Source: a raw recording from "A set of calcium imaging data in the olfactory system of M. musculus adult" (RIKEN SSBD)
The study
In vivo two-photon GCaMP imaging at several stages of the adult mouse olfactory system, comparing activity during nasal airflow and during odors at several dilutions.

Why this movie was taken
It is one trial of a concentration series with guaiacol, acetophenone and blank trials. The mouse is tracheotomized and artificially sniffed, one cycle per 0.6 s (inferred). GCaMP3 reports calcium in olfactory bulb mitral/tufted cells, inferred to be dendrites in glomeruli; no structure is labeled. The odor is guaiacol 1:900 (inferred from the file label). No stimulus trace exists; onset near 55 s is inferred from signal timing in sampled trials of the series, and the offset is unknown. Both panels show the same 453 x 24 µm strip (0.66 µm per pixel, enlarged 3x). Top: lightly smoothed fluorescence, fixed contrast. Bottom: dF/F against the 48-53 s mean, 4 µm blur: black no change, red +30%, yellow +80%, white +150% or more, blue -25%, cyan -50%. Detector offset is not subtracted. There are 214 frames, 0.103 s apart, each the mean of 3 scans, covering 48.0-69.9 s of a 73 s recording. Motion and bleaching are uncorrected, so tissue shifts can mimic signal changes.

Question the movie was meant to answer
Does fluorescence along the strip change around the inferred odor time or with the sniff cycle, and if so where, when and in which direction?

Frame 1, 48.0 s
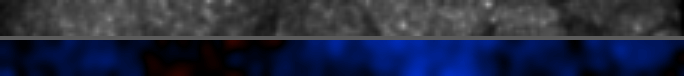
Mitral and tufted cells, the output neurons of the olfactory bulb, are being filmed, probably through their apical dendritic tufts in glomeruli. In the mouse bulb, each glomerulus collects axons from sensory neurons expressing one odorant receptor. Their glutamate excites the tufts, while periglomerular and granule cells inhibit the output cells, so calcium can rise or fall. GCaMP3 follows a rise within about 0.1 s and lets go of calcium with a half-time of 0.1–0.2 s in other work [PMC4630588]. Sensory neurons also lock to airflow without odor, partly through mechanosensation [PMC7378796], so artificial sniffing alone can drive rhythmic activity. The trial asks how guaiacol, expected near 55 s, changes that background, and in which glomeruli.

No odor is expected yet, and the dendrites are in their airflow-only state. Resting fluorescence forms finely mottled patches tens of micrometres wide, separated by dim gaps, consistent with neighbouring glomeruli or bundles of neuropil. Calcium signal in much of the strip lies below its own 48–53 s average, most strongly in a broad territory past the middle, by roughly an eighth, while a stretch about a third of the way along is at its average. Such regional differences suggest a low point in sniff-locked activity, with glomeruli at different phases, but one frame cannot exclude slow drift or tissue movement.

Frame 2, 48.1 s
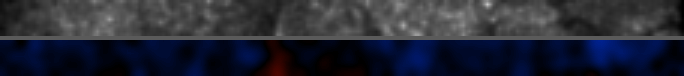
The dendrites are still in the airflow-only state, and several patches begin to climb together, probably as a sniff delivers sensory input to their tufts. In the broad territory past the middle, signal rises from about 13% below average to 5% below. The patch between the dim curved gap and the middle climbs from 7% below to its average, and the thin curved edge of neuropil at that gap goes from slightly below to about 5% above. GCaMP3 can begin such a rise within 0.1 s if glutamate has just excited the tufts.

The stretch a third of the way along does the opposite, slipping a few percent, so the patches do not share one change in brightness. The tissue stays within about 0.1 µm sideways, so lateral pulsation or breathing does not explain the new excess at the curved edge. A small depth shift remains possible, and the changes are still only a few percent. Repetition every 0.6 s at the same places would support a sniff-driven rhythm.

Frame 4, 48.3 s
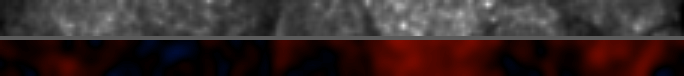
Sniff-driven excitation is the best explanation for at least one territory: the mitral/tufted dendrites just past the middle probably received a burst of sensory-neuron glutamate, and calcium entered their tufts. Their signal goes from about 5% below average to roughly 12% above it within 0.1 s, then holds at 48.3 s. The rise fills one neuropil patch and stops near its dim borders, while the bright specks inside stay in place. That pattern fits a glomerulus-sized unit brightening as a whole.

The territory near the far end follows about one frame later, reaching 9% above average, whereas the patch between the two stays near baseline. Different receptor inputs or local inhibition could produce this uneven recruitment and delay, though a focus shift could contribute. The first third of the strip only returns to around average, and the curved edge keeps a small excess of about 5%. No odor is expected yet, so airflow is the likely drive; recurrence about 0.6 s later would test it.

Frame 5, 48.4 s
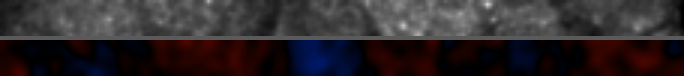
Calcium in the mitral/tufted dendrites just past the middle is already falling, as expected between brief sniff-driven inputs. The territory drops from about 11% above average to 3% above in 0.1 s. That is quick but within reach of GCaMP3, which releases calcium with a half-time of 0.1–0.2 s in other work [PMC4630588], especially if steady airflow keeps dendritic calcium well above its true floor. The bright specks dim without moving sideways, and the fine texture stays the same, so little suggests another focal plane, although a small depth shift cannot be ruled out.

The neighbouring patch, between the curved edge and the middle, falls as a unit to about 6% below average, while the stretch before that edge rises to about 5% above. Glomeruli driven at different sniff phases would behave like this, with periglomerular inhibition perhaps sharpening the falls. The far-end territory keeps a weaker excess of about 5%. Repetition at the same places and delays in later sniffs would strengthen the case, though sniffing could also move the bulb.

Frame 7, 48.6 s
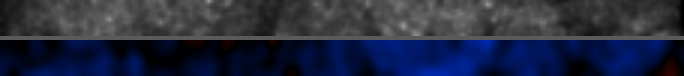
The mitral/tufted dendrites have come back close to their 48.0 s state, one inferred sniff cycle later, so the strip now looks rhythmic. The territory just past the middle continues down through 6% to about 11% below average, and the far end also dips to 7% below. As at 48.0 s, the stretch a third of the way along is among the least reduced, after holding its slight excess one frame longer. The patch between the curved edge and the middle was already low and partly recovers while its neighbour falls.

This staggered timing makes a uniform brightness drift unlikely, and fits glomeruli that receive airflow input at different sniff phases. The drop from peak to trough, about 22 points in 0.3 s, is compatible with GCaMP3 decay once calcium entry stops, and the specks dim in place without lateral movement. Ventilation- or sniff-linked depth movement may still add to it. One cycle cannot separate them.

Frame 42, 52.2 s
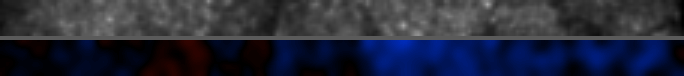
The mitral/tufted dendrites are still in a steady airflow-only rhythm, repeating every 0.60 s. Six inferred sniffs later, the territory just past the middle is again about 10% below average and the resting neuropil looks unchanged, so no odor response or clear drift has begun. Its swing is about 11% either side of the mean, and the other patches swing by 3–8%.

Within one sniff, the patches take turns. The patch between the curved edge and the middle leads by about 0.05 s, followed by the territory past the middle, then the far end and its near neighbour within 0.1 s. The stretch a third of the way along brightens about 0.2 s after the middle. Each change largely stops at a dim border while specks stay in place, as expected if each glomerulus has its own receptor input, airflow sensitivity and local inhibition. A blank trial of the same strip shows almost the same order and delays, so this is a stable property of these glomeruli.

One sniff stands out: near 49.5 s the middle's far-side neighbour alone reaches about 20% above average, two to three times its usual peak, then rejoins the rhythm. That suggests an extra spontaneous burst in one glomerulus. The falls could reflect inhibition cutting calcium entry between small transients, though sniff-locked depth motion may still contribute.

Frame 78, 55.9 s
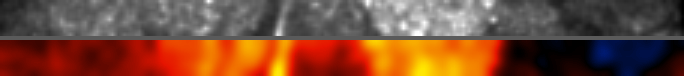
Guaiacol has probably reached the receptors, and selected glomeruli now hold far more calcium in their mitral/tufted dendrites than airflow alone produced. The patch a third of the way along leads, at about 23% above average by 55.3 s and 44% a frame later. The territory just past the middle catches up within 0.1 s, and both then keep a raised floor through a whole sniff. Sensory-neuron glutamate probably arrives with each sniff, before GCaMP3 and calcium can recover: the middle territory sags to roughly 25% at 55.7 s, then climbs to about 60% at 55.9 s. The middle also brightens, to about 50%, in this series' blank trial, so a valve or flow change, or residual odor, may start part of its response. No other patch does so in the blank, which makes guaiacol the likelier cause there.

The first stretch joins later and weakly, at 15–20%. The patch between the curved edge and the middle stays near baseline until 55.9 s, when it rises about 20%, perhaps recruited by the second odor sniff. The far end stays around or below average, within its airflow range, so inhibition is unproven.

Fixed specks and sharp borders argue against movement as the main cause. The process at the curved edge has risen by about 60% while neighbouring tissue shifts by less than 0.2 µm, so it is probably an active dendrite or other neurite.

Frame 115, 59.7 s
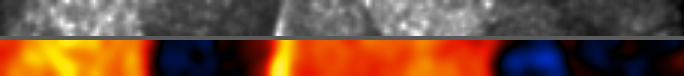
The bulb's output to guaiacol has been reorganised rather than simply maintained: some glomeruli joined late while an early leader dropped out. The mitral/tufted dendrites in the first stretch jump from about 15% above average to 60% near 56.2 s, peak above 90% at 57.5 s, and then swing between 45% and 70%. The patch a third of the way along sinks over about 2 s to baseline or slightly below. The patch beyond the curved edge peaks near 60% at 56.8 s and now holds about 30–50%, whereas the middle territory peaks at 85% near 56.7 s and slides to roughly 30–55%.

Fast receptor adaptation or periglomerular inhibition could end the early response. Slower odor access or weaker receptor affinity could delay the others.

Active dendrites still follow each sniff on a raised floor, with the middle territory peaking about 0.2 s before the first stretch. The middle's far-side neighbour has sunk to about 10–18% below average, and the airflow rhythm there and at the far end has shrunk by half or more. The blank trial keeps that rhythm, so lateral inhibition, unproven earlier, is now more plausible, though slow local drift may contribute to the lower mean. The curved process also stays bright amid fixed specks, favouring an active dendrite over brief displacement.

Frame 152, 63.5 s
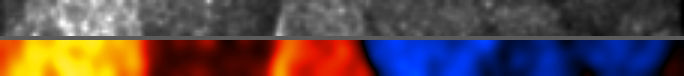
The glomeruli change together near 61.5 s, probably because guaiacol delivery ended, and their output has now split: the mitral/tufted dendrites just past the middle have switched from excited to suppressed, while those in the first stretch remain strongly active. The middle territory had already faded to about 20% above average; from 61.6 s it falls through its average within 0.2 s and reaches about 24% below by 62.4 s. The first stretch instead surges from about 60% to 96% at 62.2 s before easing to 60–75%. The curved process loses nearly half its excess between 61.6 and 62.0 s. The patch beyond the curved edge peaks at 57% and then eases to 20–35%, meeting the suppressed middle at a sharp slanted border, so the two can respond independently.

The same strip steps at about this time in blank, acetophenone and other guaiacol trials, which points to a common valve or flow switch. Loss of odor-driven inhibition could then release the first stretch, with residual guaiacol or slow receptor deactivation sustaining it. Receptor adaptation, periglomerular inhibition or weakened airflow input could cause the middle's undershoot.

The patch a third of the way along has regained its full airflow rhythm around average, which argues against uniform bleaching. The middle still rises slightly when the first stretch dips, with a third to a half of its pre-odor swing, so some sniff-locked input survives.

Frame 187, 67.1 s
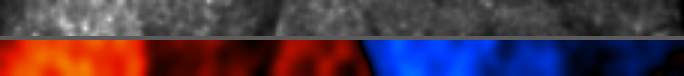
Guaiacol-evoked excitation is waning while suppression persists, so the two have separate time courses. The mitral/tufted dendrites in the first stretch fall from about 60–75% above average to roughly 30–45% across a sniff. This decline over seconds is too slow for GCaMP3 decay alone and implies weakening but continuing input, perhaps from odor clearance, receptor deactivation or adaptation. The patch beyond the curved edge now swings from about baseline to 10–15% above. The curved process dims too but keeps its excess when that patch dips, consistent with a separately driven dendrite.

The middle territory has sunk further, from 9–24% below average around 64 s to 21–27% below, and its rhythm has shrunk to about a quarter of the pre-odor swing. That is roughly twice as deep as its pre-odor trough of 10–14% below, so it has lost more than its airflow-driven transients: the standing calcium beneath them has dropped too. Lingering inhibition or weakened sensory input could remove both.

The far end briefly returns to or slightly above average within the sniff, while the middle does not, so bleaching or common movement cannot easily explain this local suppression.

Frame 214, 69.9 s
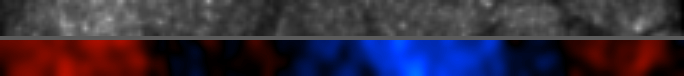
Guaiacol-evoked excitation has nearly ended, and much of the strip is returning to its airflow rhythm, but the middle glomerulus has not recovered. Calcium in the mitral/tufted dendrites of the first stretch is now only about 15–25% above average through a whole sniff. The patch beyond the curved edge sits slightly below average, and the curved process has lost most of its excess. This shared decay suggests odor clearing or receptor deactivation.

Airflow drive clearly continues: the far end swings between slightly below average and about 10% above, and the patch a third of the way along follows about 0.1 s later with a rise of similar size, much as before odor.

The middle territory still moves little, at about 22–29% below average. Receptor adaptation after its strong excitation, or lasting presynaptic inhibition, could explain this. Its far-side neighbour, suppressed after at most one small rise at odor onset, reaches about 4% below average late in this sniff, but this is a rhythmic peak: its mean is still about 12% below, as it was at 63–65 s. Its rhythm is growing back, which fits partial return of airflow input, but its suppression is not yet clearly lifting. Slow local drift cannot be excluded.

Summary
In the olfactory bulb, each glomerulus passes input from one receptor type to mitral/tufted dendrites, while local inhibition shapes the output. From 48 to 55 s, airflow alone accompanied a 0.60 s rhythm, about ±11% in the middle territory and ±3–8% elsewhere, staggered between neighbouring patches. From about 55.3 s, inferred guaiacol arrival, the patch a third of the way along and the middle territory brightened first. The first stretch rose weakly at about 55.5 s, jumped near 56.1 s and rippled once per sniff. The middle peaked at 85% near 56.7 s and then faded. By 59.7 s the early leader had returned to baseline, while the patch beyond the curved edge was active. Near 61.5 s, probably odor offset, the first stretch surged to 96% while the middle fell from about 20% above average to 24% below within a second. Excitation faded through 67–69.9 s, but the middle stayed 22–29% below. Glomerulus-specific input probably combines with adaptation and inhibition to produce these different time courses.

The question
Largely answered. Around the inferred odor time, fluorescence rises in selected patches (55.3–56.2 s), including the first stretch and the patch beyond the curved edge. It falls to 10–18% below average in the middle's far-side neighbour during the response, and in the middle itself from 61.8 s to the end. Fixed specks, sharp borders and opposite directions argue against movement or bleaching as the main cause. Sniff-cycle changes run through the whole movie; their order and delays before odor repeat closely in the blank and other odor trials, and lateral tissue motion at the sniff rate is about 0.02 µm or less, though depth motion is not excluded. The blank trial shows no response in the first stretch, the patch a third of the way along or the patch beyond the curved edge at onset, but the other guaiacol trials do, so guaiacol is the likely cause there. The middle is different: the blank also raises it to about 50%, so part of its onset may come from valve or flow changes or residual odor. No stimulus trace confirms the timing.

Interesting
First, the first stretch surges near 61.5 s while its sniff ripple continues. A rise near the same time also occurs in the other guaiacol trials, after acetophenone, which had not excited this stretch, and faintly in the blank. That points to an offset-linked event: release from inhibition, a flow change at the valve, or both. Some juxtaglomerular neurons are known to fire at odor offset [PMC3578271]. Record valve and flow timing, and vary odor duration.

Second, the middle territory goes from strong excitation to suppression about twice as deep as its pre-odor trough, losing most of its rhythm. With stronger guaiacol (1:300) it switches off by about 58.5 s, before the inferred offset; with weaker guaiacol (1:2700) it stays active to about 61.5 s and later recovers its rhythm. Acetophenone suppresses it with almost no excitation. Adaptation alone therefore cannot explain all its suppression; lateral inhibition is plausible, and stronger glomerular excitation goes with stronger suppression elsewhere in other work [PMC11908152]. I am confident of the pattern, less of the mechanisms. The weaker drop in its far-side neighbour could include drift. Image sensory axon terminals alongside the dendrites, and block GABA receptors locally.

Third, before odor, the patches peak at different times spread over about 0.25 s of the 0.6 s sniff, in much the same order in every trial examined. This could reflect different airflow sensitivity or inhibition. Confidence is fairly high that the stagger is real, lower for its cause. Co-image a calcium-insensitive red fluorophore, change sniff rate, and stop nasal airflow while ventilation continues.

